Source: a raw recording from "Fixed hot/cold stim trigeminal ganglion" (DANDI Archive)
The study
The authors use two-photon calcium imaging in larval zebrafish while flowing water is warmed and cooled in a fixed sequence, to study how trigeminal ganglion neurons (head somatosensory neurons) respond to hot and cold. The description also names the lateral hypothalamus.

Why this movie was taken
It is one of several planes (index 0) from fish 49, 5 days old, nac -/-; Elavl3-H2B:GCaMP6s, each with its own run. Nuclear GCaMP6s in neurons brightens as calcium rises. The file name says 'vglut', possibly an unlisted second label. One grey panel is aimed at the trigeminal ganglion; neighbouring brain and ganglia may be included, and no structure is labelled. 198 frames, each averaging 13 raw frames (5.4 s), cover 0-1073 s, so faster changes are blurred; 0.434 µm per pixel, fixed contrast, lightly smoothed. No motion or bleaching correction; sideways or depth shifts can mimic activity. Water temperature: about 24 °C at first, 19.6 at 82 s, 24.6 at 111 s, 29.8 at 179 s, 33.0 at 231 s, about 32 to 309 s, 18.7 at 417 s, held to 497 s, 24.9 at 545 s, 31.8 from 664 to 731 s, 25.5 at 813 s, 18.5 from 930 to 971 s, 28.5 at 1024 s, 25.5 at 1053 s, 30.9 at the end.

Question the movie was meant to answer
Does nuclear fluorescence change with water temperature, in which cells, and at which phases of warming or cooling, if any?

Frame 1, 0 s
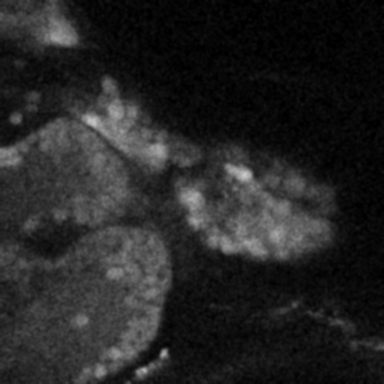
Two compact clusters of neurons lie just outside the rounded brain lobes, one against the brain's edge and a larger oval one farther lateral. At least one is probably the trigeminal ganglion; the other could be part of it or a neighbouring cranial ganglion, such as lateral line or facial. Trigeminal neurons send a peripheral axon to free endings in the head skin and a central axon into the hindbrain, releasing mostly glutamate. In other work, temperature-gated channels, including TRP channels, depolarise subsets of these cells, and the resulting spikes admit calcium. Nuclear GCaMP6s reports that calcium with a lag and slow decay, so it smooths over individual spikes.

The experiment warms and cools the water to ask which neurons follow heat, cold or the change itself, and whether brain neurons are recruited too.

At about 24 °C the fish is at baseline. Ganglion nuclei already differ: a few, including an elongated pair at the oval cluster's edge nearer the other cluster, outshine their neighbours, while central brain areas are dim, probably neuropil with few nuclei. One frame cannot separate tonic activity from stronger expression, a second label or focal depth; only changes tied to temperature can.

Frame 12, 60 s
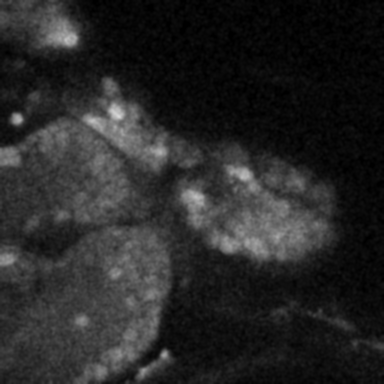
A few scattered neurons raise their nuclear calcium as the water, nearly steady until about 35 s, cools from 24.0 °C toward its first cold point (19.6 °C at 82 s), while most of the oval cluster holds near baseline. An isolated cell just outside the upper brain lobe is dimmest at 11-16 s, brightens by 38 s and stays bright. A round nucleus in the brain-edge cluster begins to rise at about 54 s (22 °C) and stands out by 60 s, as do one in the separate tissue beyond it and one in the brain between the two lobes.

The two cells outside the brain brighten some 20 s into the steep cooling, which fits cold-activated sensory neurons known from other work, but spontaneous firing is still possible after one trial. The isolated cell rises just as cooling starts, so its link to cold is weaker. A brain nucleus at the upper lobe's inner border brightens around 38-44 s and fades by 49 s, which looks more like a spontaneous burst than a sustained cold response. Fine texture also changes in the oval cluster and lower lobe, so a slight depth shift may contribute. Repetition in later cooling phases would be the test.

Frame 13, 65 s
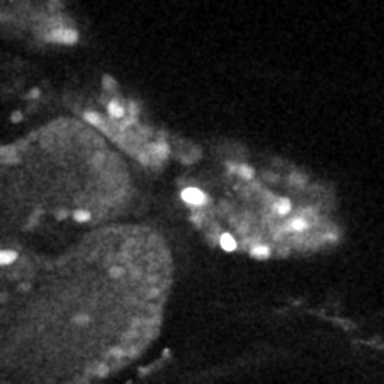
A sparse set of neurons in the oval cluster has fired strongly and almost together. Two nuclei at its edge, both only moderately bright at 60 s, now saturate the display within one averaging step, and a third beside them and two inside the cluster also rise sharply. Most neighbours stay flat or dim slightly, so the drive is selective.

The water is on its way to its 19.6 °C low, so these are candidate cold- or cooling-responsive cells, and the oval cluster becomes the stronger candidate for the trigeminal ganglion. One nucleus between the brain lobes and another deeper in the brain brighten too, perhaps downstream of this input.

Texture also shifts across the field, so a small depth change may contribute, especially for the two interior nuclei. A twitch could cause both the shift and mechanosensory firing. The isolated cell outside the upper lobe has now dimmed, which weakens its earlier reading as a sustained response.

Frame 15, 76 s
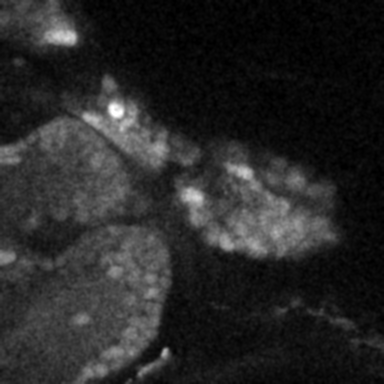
The co-active neurons of the oval cluster have stopped firing strongly, and their calcium is clearing before the water reaches its 82 s low. The saturated nucleus nearest the other cluster fades stepwise through 71 s and is only moderately bright now. Its edge partner falls further, and the third edge cell and the two inside are nearly back among their neighbours. If cooling drove them, the response is phasic; a single touch- or movement-driven burst would look similar and suits the tissue jump of about 1 µm at 65 s, among the largest so far.

The nucleus between the brain lobes faded within one step and the deeper one nearly as fast, so both were active only briefly, if they stayed in focus. Scattered nuclei beyond the upper lobe also vanish while lower-lobe nuclei sharpen, so a depth shift probably exaggerates some losses.

Cells outside the oval cluster behave differently. One round nucleus in the brain-edge cluster strengthens through 76 s, and nuclei in the separate tissue beyond that cluster brighten in parallel. Both keep climbing as the water falls below 22 °C, making them better candidates for cold-driven activity.

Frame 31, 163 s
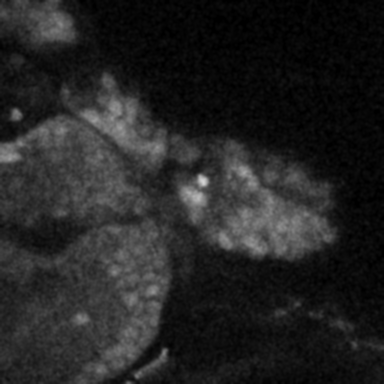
The cold-activated neurons outside the oval cluster stop firing, or drop to a low rate, as the water rewarms. Calcium in the round brain-edge neuron stays high to 87 s, has clearly fallen by 93 s and is near its neighbours' level by 103-120 s, when the water is back at about 24.6 °C. Nuclei in the separate tissue beyond follow the same course, which makes one spontaneous burst in one cell a less likely explanation.

Renewed warming is then joined by a second burst in the oval cluster. At 158 s (about 28 °C, rising fast) the edge nucleus nearest the other cluster, one farther along that edge and one inside jump together, then fall back by 163 s. The three appear to be the cells that fired at 65 s during cooling, so neither cold nor warmth alone explains them; firing evoked by movement or touch, or by temperature change of either sign, fits better.

A small nucleus beside the edge cell nearest the other cluster rises more slowly, from 158 s to an intense peak at 163 s (29 °C), and is a candidate warm- or warming-responsive cell. Texture shifts between these frames, so a depth change may help reveal it. Most ganglion neurons stay near baseline.

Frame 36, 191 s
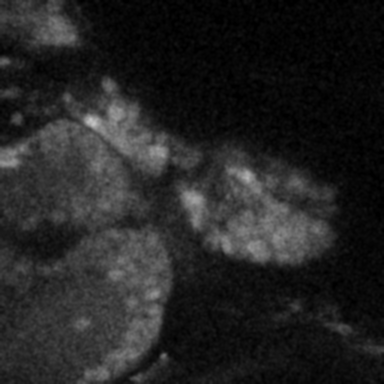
A few neurons of the oval cluster fire together once more, now close to the top of the first warm step. At 174 s (29.6 °C) the edge nucleus nearest the other cluster and one farther along the edge saturate, and an interior nucleus brightens. They appear to be the same cells that fired together at 65 s in cooling and at 158 s in early warming, so the group is not specific to cold. Touch- or movement-driven firing, spontaneous synchrony or sensitivity to change in either direction would fit better. By 180 s all have returned close to baseline, fast for nuclear GCaMP6s, so brief movement in depth may contribute; tissue moved about 0.7 µm at the burst, several times the usual step.

The small warm candidate fades from 169 s and is lost by 180 s as warming levels off, so it is phasic at most.

In the brain-edge cluster, one nucleus against the brain dips during warming, then recovers by 191 s, and another at the end facing the oval cluster does likewise. Both recover after 179 s, when the water has turned and is cooling slightly from 29.8 to about 29 °C, so they are candidates for suppression by warming or excitation by mild cooling. Tissue appearing above the upper lobe suggests a plane shift may contribute.

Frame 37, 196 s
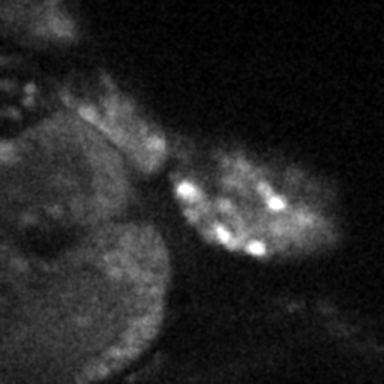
At least four neurons of the oval cluster fire strongly and together while the water is in a brief dip, near 28.6 °C after easing from 29.8 °C. Within one averaging step the edge nucleus nearest the other cluster, two nuclei farther along that edge and one on the cluster's opposite side saturate, while most neighbours stay dim. More cells take part than at 174 s, although the water is now slightly cooler, so rising heat does not explain the recruitment.

The tissue jumps at the same moment by about 2.2 µm, the largest step so far and more than ten times a typical one. Both clusters shift, brain nuclei blur and the strands beyond the cluster fade. A movement of the fish could therefore have excited mechanosensory trigeminal or lateral-line neurons, or whatever excited the neurons could have triggered the movement. A new focal depth may also expose cells that were already active, although general dimming elsewhere argues against a simple brightness gain.

The edge cell nearest the other cluster fires for at least the fourth time, with cooling, warming and near-steady warmth all represented, so it is not temperature-specific. In the brain-edge cluster, the nucleus against the brain dims, but the frame is blurred.

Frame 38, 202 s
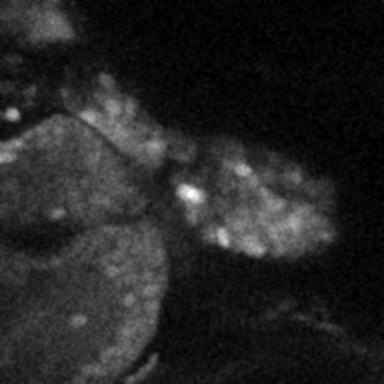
The oval cluster's shared burst does not last. At 202 s the water is still only about 29 °C, just starting to warm again after its dip. The nucleus on the far side of the cluster is lost within one averaging step, and the two farther along the edge drop to moderate brightness. Nuclear GCaMP6s usually clears more slowly, so tissue movement probably accounts for much of this: brain nuclei sharpen again and the strands beyond the cluster return. The 196 s burst therefore looks like firing around a movement, with a brief depth shift exposing some of the cells, rather than a graded response to temperature.

The edge neuron nearest the other cluster stays very bright beside its partner, so its high calcium is better supported, though its activity in cooling and warming alike argues against temperature specificity.

An isolated cell outside the upper lobe, one nucleus between the lobes and one deep in the lower lobe now stand out. They could be firing after the burst or simply back in focus.

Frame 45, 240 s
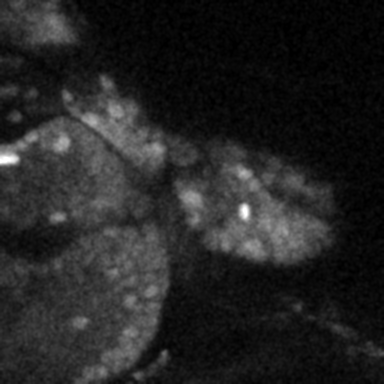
Two neurons enter a sustained high-calcium state as the water approaches and passes its 33.0 °C peak. One, inside the oval cluster, emerges by 212 s (about 31 °C), is strong by 218 s (32 °C) and is still saturated at 240 s. The other, on the upper lobe's margin farthest from the lower lobe, brightens at 207 s and saturates from 212 s. The interior cell is the best candidate so far for a tonic heat-sensitive trigeminal neuron, and the brain cell could receive such input, but their similar timing does not show a connection. A focal shift could have exposed them, although the plane looks fairly steady afterwards. Falling calcium during the coming cooling, and recurrence at the next warm hold, would be the test.

The edge neuron nearest the other cluster saturates until 207 s, then drops by 212 s while warming continues, so its activity is phasic. The nucleus between the lobes and one inside the upper lobe rise and fall repeatedly, which suggests intermittent firing rather than following the temperature.

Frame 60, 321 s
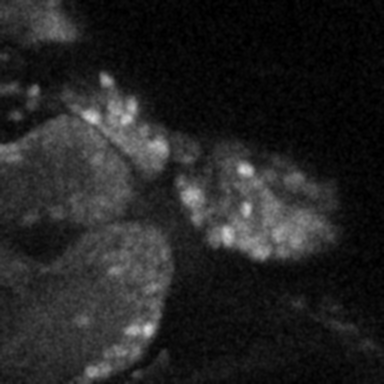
The heat hold does not keep its two best candidates active. The oval cluster's interior neuron falls sharply by 251 s and is near its neighbours' level from 267 to 311 s, although the water stays near 32 °C. The cell on the upper lobe's margin drops, saturates again at 267 s, then stays lower. A tonic heat signal therefore looks unlikely: adaptation or a phasic burst fits the interior cell better, and the brain cell appears to fire intermittently. Other cells flash in the steady warmth: the lower partner of the oval cluster's edge pair at 289 s, and at 300 s the small nucleus that peaked at 163 s, which weakens its reading as a warming cell.

The upper brain-edge cluster changes before real cooling begins. From about 255 s its round nucleus and the cells touching it creep upward, after the water has slipped from 33 to 32 °C, which could reflect that small fall, release from a heat-suppressed state or slow drift.

At 316-327 s, as cooling starts (31.6-31 °C), the interior neuron flashes again. By 321 s nuclei on opposite edges of the oval cluster and a few along the lower lobe's margin brighten too, and the brain-edge cells rise further. Tissue shifts and the lateral strands fade, so depth change or movement could explain part of this. Persistence through the cold hold would favour tonic cold sensitivity.

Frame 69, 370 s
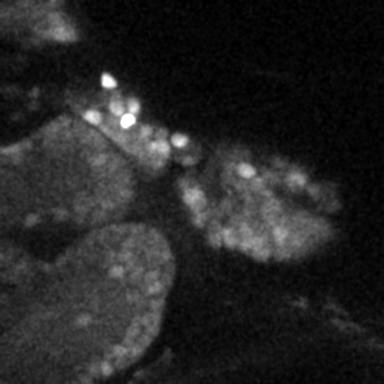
Several neurons in and beside the brain-edge cluster build up nuclear calcium as the water cools from about 31 °C to 25 °C. A neuron deeper in the cluster, touching the round cell that was active in the first cooling, rises from 316-327 s and is saturated from 354 to 370 s. The round cell itself follows later, brightening only from about 354 s (27 °C). The cluster's outermost cell climbs gradually to saturation, and a neuron in the gap between clusters, invisible at 327 s, is clear by 338 s, peaks around 354-359 s, then eases. Staggered, maintained rises amid steady neighbours fit cooling-driven sensory input better than a twitch or plane shift, though small cells beyond the upper lobe fade.

These cells rise well above the temperature that was baseline earlier, so they probably encode cooling relative to recent warmth rather than absolute cold. The brain-edge cluster therefore looks the stronger candidate for cold thermosensors in this plane. In the oval cluster, the interior neuron flashes at 327 s and weakly at 343 s, and two edge cells flash together only at 354 s with another tissue step, so none is tonically cold-driven; one outer-edge cell is just beginning to rise.

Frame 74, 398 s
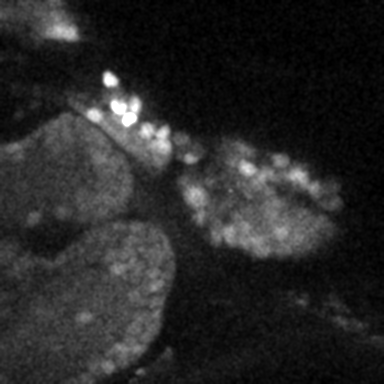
The brain-edge cluster recruits more neurons as the water keeps cooling, from 25 °C to about 21 °C. The deeper neuron and the outermost cell stay saturated or nearly so. The round neuron that answered the first cooling, only moderately bright at 370 s, now climbs to saturation, and two nuclei at the end facing the oval cluster rise from about 376-381 s and stay up. Staggered onsets suggest different cold thresholds, so the number of active cells could signal how far the water has cooled, although slow calcium build-up or the small tissue drift could contribute.

The gap neuron does the opposite: bright through 381 s, it drops at 387 s and is dim by 392-398 s while its outline remains visible, so it probably adapted or passed its preferred temperature range. A second nucleus in the gap rises as it fades. Nuclei in the separate tissue beyond the brain-edge cluster brighten again, as they did in the first cooling.

Teleost fish have lost TRPM8, the main mammalian cold channel [PMC8857925], so another channel, or closure of leak potassium channels, may depolarise these cells.

Three nuclei along the oval cluster's outer edge also brighten, some strongly, so cooling recruits that cluster too, though a depth shift could help reveal them.

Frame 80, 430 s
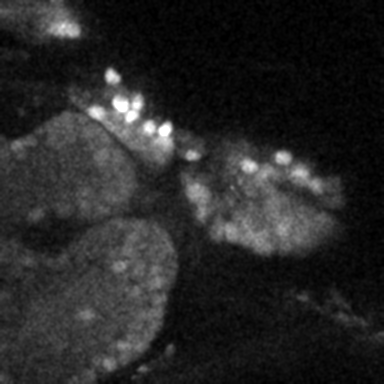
The brain-edge cluster carries its cold response into the hold, but its neurons no longer act alike. As the water falls to 18.7 °C at 417 s, the neuron at the end facing the oval cluster climbs to saturation by about 414 s and stays there. Its companion peaks around 409-419 s and eases slightly. Of the two touching, saturated neurons, the round one stays saturated while the one deeper in the cluster starts to fade by 425-430 s, as does the outermost cell, more mildly.

With cooling over, firing driven by temperature change should wane, whereas firing driven by cold itself should persist. This split therefore hints at faster and slower adapting cold responses side by side, though slow indicator decay and the small tissue drift leave it provisional.

In the oval cluster, three outer-edge neurons are now raised. The last to be recruited, which passed half its rise only near 21 °C, more than trebles its baseline signal by 419 s and holds to 430 s, while the two beside it level off or ease. Most of the cluster changes little, so depth drift alone is unlikely and a minority of cold-responsive cells lies there too. Nuclei in the separate tissue beyond the brain-edge cluster peak as cooling ends, at 409-419 s.

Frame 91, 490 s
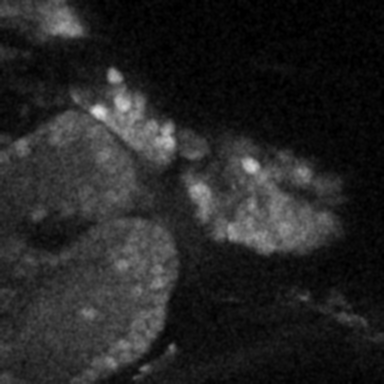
Most of the cold-responsive neurons adapt while the water stays at about 18.6 °C. In the brain-edge cluster, the round neuron, its touching neighbour and the pair at the end facing the oval cluster lose nuclear calcium gradually. The end cell is no longer saturated by about 452 s, and by 490 s the round, outermost and end cells keep roughly 40% of their peak rise, the others less. The oval cluster's outer-edge neurons keep a fifth to a third, and the gap cells almost none.

Bleaching or defocus is unlikely to explain this alone, because the surrounding tissue dims far less. The decline takes tens of seconds, so firing probably wanes through channel inactivation or altered excitability, with indicator decay adding lag. These cells therefore signal mainly cooling, with at most a partial tonic component.

Nuclei in the separate tissue beyond the brain-edge cluster behave differently: after an initial fall they level off by about 463 s and hold near 40% of their rise, which looks more like a tonic cold signal. The neuron against the brain and one in the upper oval cluster stay bright but decline slightly. Rewarming will test them all. A nucleus at the upper lobe's edge flashes at 468-474 s and fades within seconds, probably spontaneously.

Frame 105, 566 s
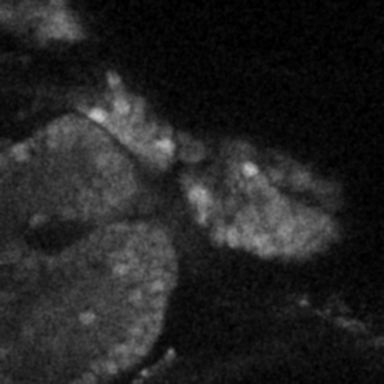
Rewarming removes what was left of the cold response without visibly recruiting a warm one. In the brain-edge cluster, the round and outermost neurons keep losing nuclear calcium after the cold hold ends at 497 s and are close to baseline by 528-540 s (about 23-24 °C); at 566 s the water is near 25 °C. At the end facing the oval cluster, one small nucleus merges into its surroundings around 517 s while another stays moderately bright. Most of these cells declined chiefly during the hold, so continued adaptation and indicator decay could account for the rest, and a slow tissue drift may hide small cells.

Nuclei in the separate tissue beyond the brain-edge cluster make a clearer case. Level through the end of the hold, they start to fall by 518 s (21 °C) and reach baseline by 528-540 s, as a tonic cold drive would when removed.

The neurons against the brain and in the upper oval cluster dim by only about 15%, little more than the general dimming of the brain nearby, which leaves little room for tonic cold drive; steady firing or high sensor expression fits better.

A neuron on the lower lobe's margin saturates at 539 s and has faded by 556 s, probably a spontaneous burst. The oval cluster otherwise stays quiet, so rising temperature alone, over this range, does not re-excite its earlier responders.

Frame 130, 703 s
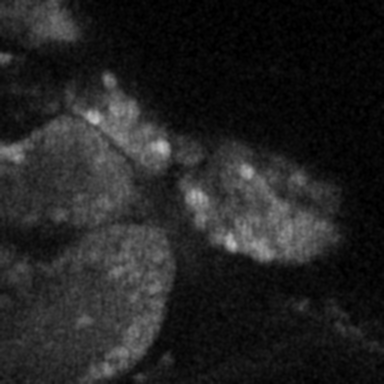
The oval cluster stays quiet until the steep part of the warming, then a few of its edge neurons fire briefly. At 654 s (30 °C, still rising) the edge cell nearest the other cluster and another farther along that edge jump together for one averaging step, as the same pair did at 158, 174 and 196 s. Once the water is held at 31.8 °C, the lower partner of the pair nearest the other cluster brightens from 681 s, peaks at 686 s and fades by 703 s, and a nucleus inside the upper lobe flashes at 681 s. The farther edge cell is not steadily active: it brightens at 670-681 s, falls back, and brightens again at 703 s. Any heat response is therefore sparse and mostly brief.

The return of the edge pair in a second warming modestly supports sensitivity to warming, but it also fired together in both coolings, and the 654 s burst again comes with a tissue step of about 0.4 µm, so movement remains a good explanation. A slower depth shift, with the nucleus between the lobes lost and the lateral strands faded by 703 s, could contribute.

The interior neuron that saturated near 33 °C shows no clear return, further weakening its heat reading; a slightly cooler peak or missed focus could explain that. In the brain-edge cluster, the cooling responders show no comparable rise, consistent with selectivity for cooling.

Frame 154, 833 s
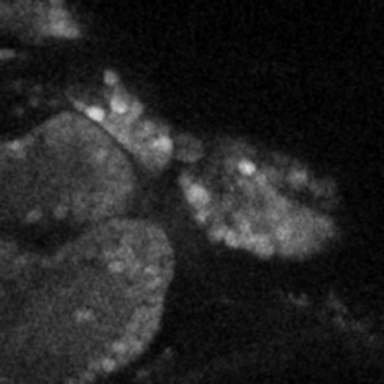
Cooling from the second warm hold again recruits the brain-edge cluster, the best evidence yet that it contains cooling-sensitive neurons. Its outermost cell brightens by 746-757 s (31 °C) and peaks around 790 s. Two nuclei deeper in the cluster rise by 779-790 s (about 28 °C), and the one that led in the first long cooling nears saturation at 812 s. The round neuron is bright by 812 s and remains so at 833 s. As before, responses begin well above the cold range, so recent warmth seems to set the reference.

The nearly saturated nucleus is lost by 833 s and the outermost cell dims just as cooling almost stops: after 813 s the water drifts down at only about 0.02 °C per second, against about 0.09 before. Their decay therefore fits neurons driven by the rate of cooling, though the rapid loss may include defocus.

The neurons against the brain and in the upper oval cluster also brighten moderately; cooling may modulate them, but general brightening of nearby tissue accounts for part of it. Small nuclei appearing along the brain margins suggest a depth shift contributes. The oval cluster's far edge cell fades by 724 s, fires again at 730-735 s and has faded by 746 s, so its activity in the warmth is intermittent.

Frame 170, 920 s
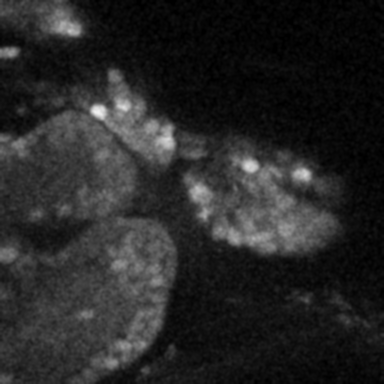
A neuron on the oval cluster's outer edge now starts firing late in the cooling, at a site that was also recruited in the first long cooling. Its nuclear calcium stays modest through 877 s, rises by 893 s (about 22 °C) and is bright at 920 s (about 19.5 °C). Then, it began near 27 °C and was half-way up by about 23.5 °C, so a fixed low-temperature threshold does not fit. The water has instead just resumed steep cooling after lingering near 25 °C, which suits a cell driven by the rate of cooling or one that had adapted. Its neighbour on the outer edge, strongly active in the first cold phase, barely rises.

In the brain-edge cluster, the neuron against the brain dips slightly until about 855 s, then climbs close to saturation by 920 s, further support for cold modulation. Nuclei at the end facing the oval cluster also brighten by 920 s, and nuclei in the separate tissue beyond the cluster rise for the third time, as they have in every cooling.

The round neuron stays only moderately bright, short of its earlier saturation. Cooling since the warm hold has been about half as fast overall, broken by the pause, so weaker recruitment would fit rate sensitivity, though adaptation could also explain it. Focus shifts by 920 s and may exaggerate the latest rises. Persistence through the 18.5 °C hold would test cold coding.

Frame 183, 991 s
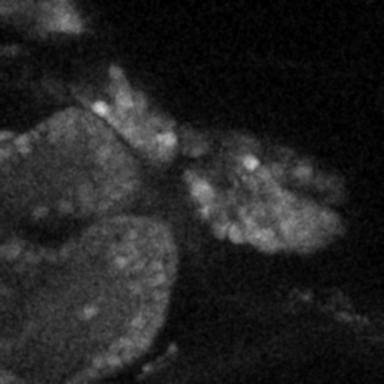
The oval cluster's outer-edge neuron adapts during the cold hold instead of sustaining its response. Its nuclear calcium peaks at 926-932 s, as cooling ends, is moderate at 942-970 s at about 18.5 °C with a small second rise at 959 s, and nears its neighbours by 991 s (about 23 °C). The cell faded in the first hold too, so adaptation is its consistent feature; rewarming could explain only the last part of the decline.

In the brain-edge cluster, the outermost cell rises at 932 s and saturates at 937-942 s together with the two neurons beside the round one. All three have faded by 959 s. These are the same cells that responded early in the previous coolings, so a late response to the end of this one is possible, but they were quiet through most of the steep fall, and a shared burst from movement or spontaneous firing remains likely.

Nuclei in the separate tissue beyond the cluster hold most of their rise at 942-975 s and decline clearly only with rewarming, as in the first hold, which makes them the best candidates for tonic cold coding. The neuron against the brain eases only slightly through the hold and early rewarming, as does the upper oval neuron. The round neuron is blurred by 991 s, when a depth shift also dims cells beyond the upper lobe.

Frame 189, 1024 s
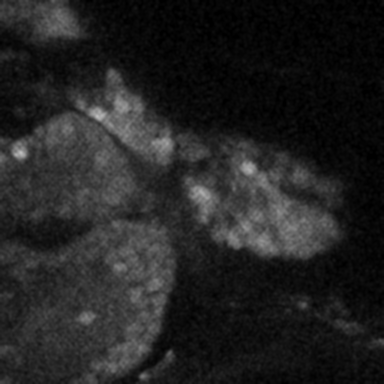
Rapid rewarming, from 18.5 °C at 971 s to 28.5 °C at 1024 s, coincides with brief firing in one small oval-cluster neuron and a longer rise in one brain cell. The small neuron, beside the edge cell nearest the other cluster, appears at 997 s (about 25 °C), fades, peaks at 1013 s (about 28 °C) and is lost by 1024 s. It is probably the warming candidate seen at 163 s, so the return modestly supports a phasic warming response. Yet a nucleus at the same site also flashed at 300 s while the water was steady near 32 °C, and it was nearly silent in the slower warming around 650 s, so spontaneous bursts or small depth shifts remain possible.

On the upper lobe's outer margin, a neuron brightens by 1002 s (27 °C), peaks around 1008-1013 s and is still raised at 1024 s. It lies close to the cell active near 33 °C but may be a different, rounder nucleus, and it gave no comparable response at 31.8 °C, so a link to warming is unproven.

The separate tissue beyond the brain-edge cluster is back to its warm level by 997-1008 s. The neuron against the brain loses calcium from about 997 s. Both fit waning cold drive, though drift and a general dimming in warmth could exaggerate the second. Most other ganglion neurons stay near baseline.

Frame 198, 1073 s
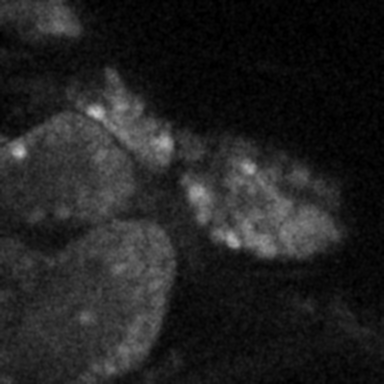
A neuron on the upper lobe's outer margin follows this last temperature reversal. Its nuclear calcium falls by 1035 s as the water cools from 28.5 °C, stays low through the 25.5 °C point at 1053 s, edges up by 1068 s and is bright again at 1073 s (30.9 °C). This strengthens its link to warming, although it showed no comparable rise during the slower warming to 31.8 °C, so rapid temperature change may matter more than heat itself. It could be a brain cell receiving warm input, but no connection is shown.

The neuron against the brain and the upper oval neuron do the reverse more weakly, brightest around 1046-1057 s and easing by the end, which fits modulation by cooling. Small nuclei beyond the upper lobe appear and vanish over the same period, and the surrounding brain dims slightly whenever the water warms, so a temperature-linked depth shift or optical effect could mimic part of both patterns.

At 1073 s a nucleus farther along the oval cluster's edge brightens, apparently the edge cell that fired in both earlier warmings but also in cooling. The recording ends too soon to test that, and most ganglion neurons remain near baseline.

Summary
Trigeminal neurons carry temperature signals from the head skin to the hindbrain. Here a small minority of ganglion neurons change calcium with temperature, and the clearest changes follow cooling. Oval-cluster edge neurons burst together at 65 s (cooling), 158 and 174 s (warming), 196 s (a slight dip near 28.6 °C), and more weakly at 354 and 654 s. Each burst comes with a larger than usual tissue step, so these cells are not temperature-specific and may report movement or touch. During cooling from the first warm hold, the brain-edge cluster recruits neurons in a staggered sequence, the first from about 316-338 s and others through 430 s. They lose most of their rise during the 18.7 °C hold, so they adapt, and rewarming does not re-excite them. The second cooling recruits part of this cluster again (746-833 s) until cooling almost stops at 813 s, and an oval-cluster neuron joins late (893-931 s). Nuclei in separate tissue beyond the brain-edge cluster brighten in all three coolings and stay partly raised through both cold holds. Warm-phase firing is sparse and mostly brief. Which cluster is trigeminal remains unproven: cooling responses here favour the brain-edge one, but another plane of the same fish shows an oval-cluster neuron active in successive warmings.

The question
Partly answered. Nuclear calcium rises in a subset of brain-edge neurons during cooling, about two- to fourfold at 338-430 s and less uniformly at 746-833 s. Of the frames shown again, 370 s is clearest: those cells far outshine their own levels at 191 s and 703 s. Responses begin near 30 °C and decline in steady cold, so they mainly report cooling, with a partial tonic component. The separate tissue beyond is the best candidate for tonic cold coding. Three oval-cluster outer-edge neurons rise in the first long cooling; one clearly returns in the second, at a lower temperature. Warm responses are not settled: the 212-240 s and 997-1073 s candidates are few or inconsistent. General brightness also falls slightly in warm water, and uncorrected depth shifts and one fish limit certainty.

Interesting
1. Brain-edge neurons respond to cooling while the water is still warm, near 29-31 °C both times, and two of them fade when cooling slows to about 0.02 °C per second after 813 s. Cooling rate probably drives them, or recent warmth resets their threshold. I am moderately confident. Equal cooling steps from different holding temperatures, at several rates, would separate these.

2. The neuron in the gap between clusters appears by 332-338 s, peaks near 354-359 s, and dims by 392 s while neighbours keep rising. It could be tuned to a middle temperature range or adapt quickly. My confidence is low, because it was not clearly recruited again. Stopping the cooling at its peak temperature would help: tuning predicts maintained firing, adaptation predicts decay.

3. Nuclei in the separate tissue beyond the brain-edge cluster rise at 54-87 s, 365-419 s and 899-953 s, hold part of that rise in steady cold, and fall promptly on rewarming. They may be a tonic cold population, but they lie at the field's edge and their identity is unknown, so confidence is moderate. Imaging them in depth with long cold holds would test it.

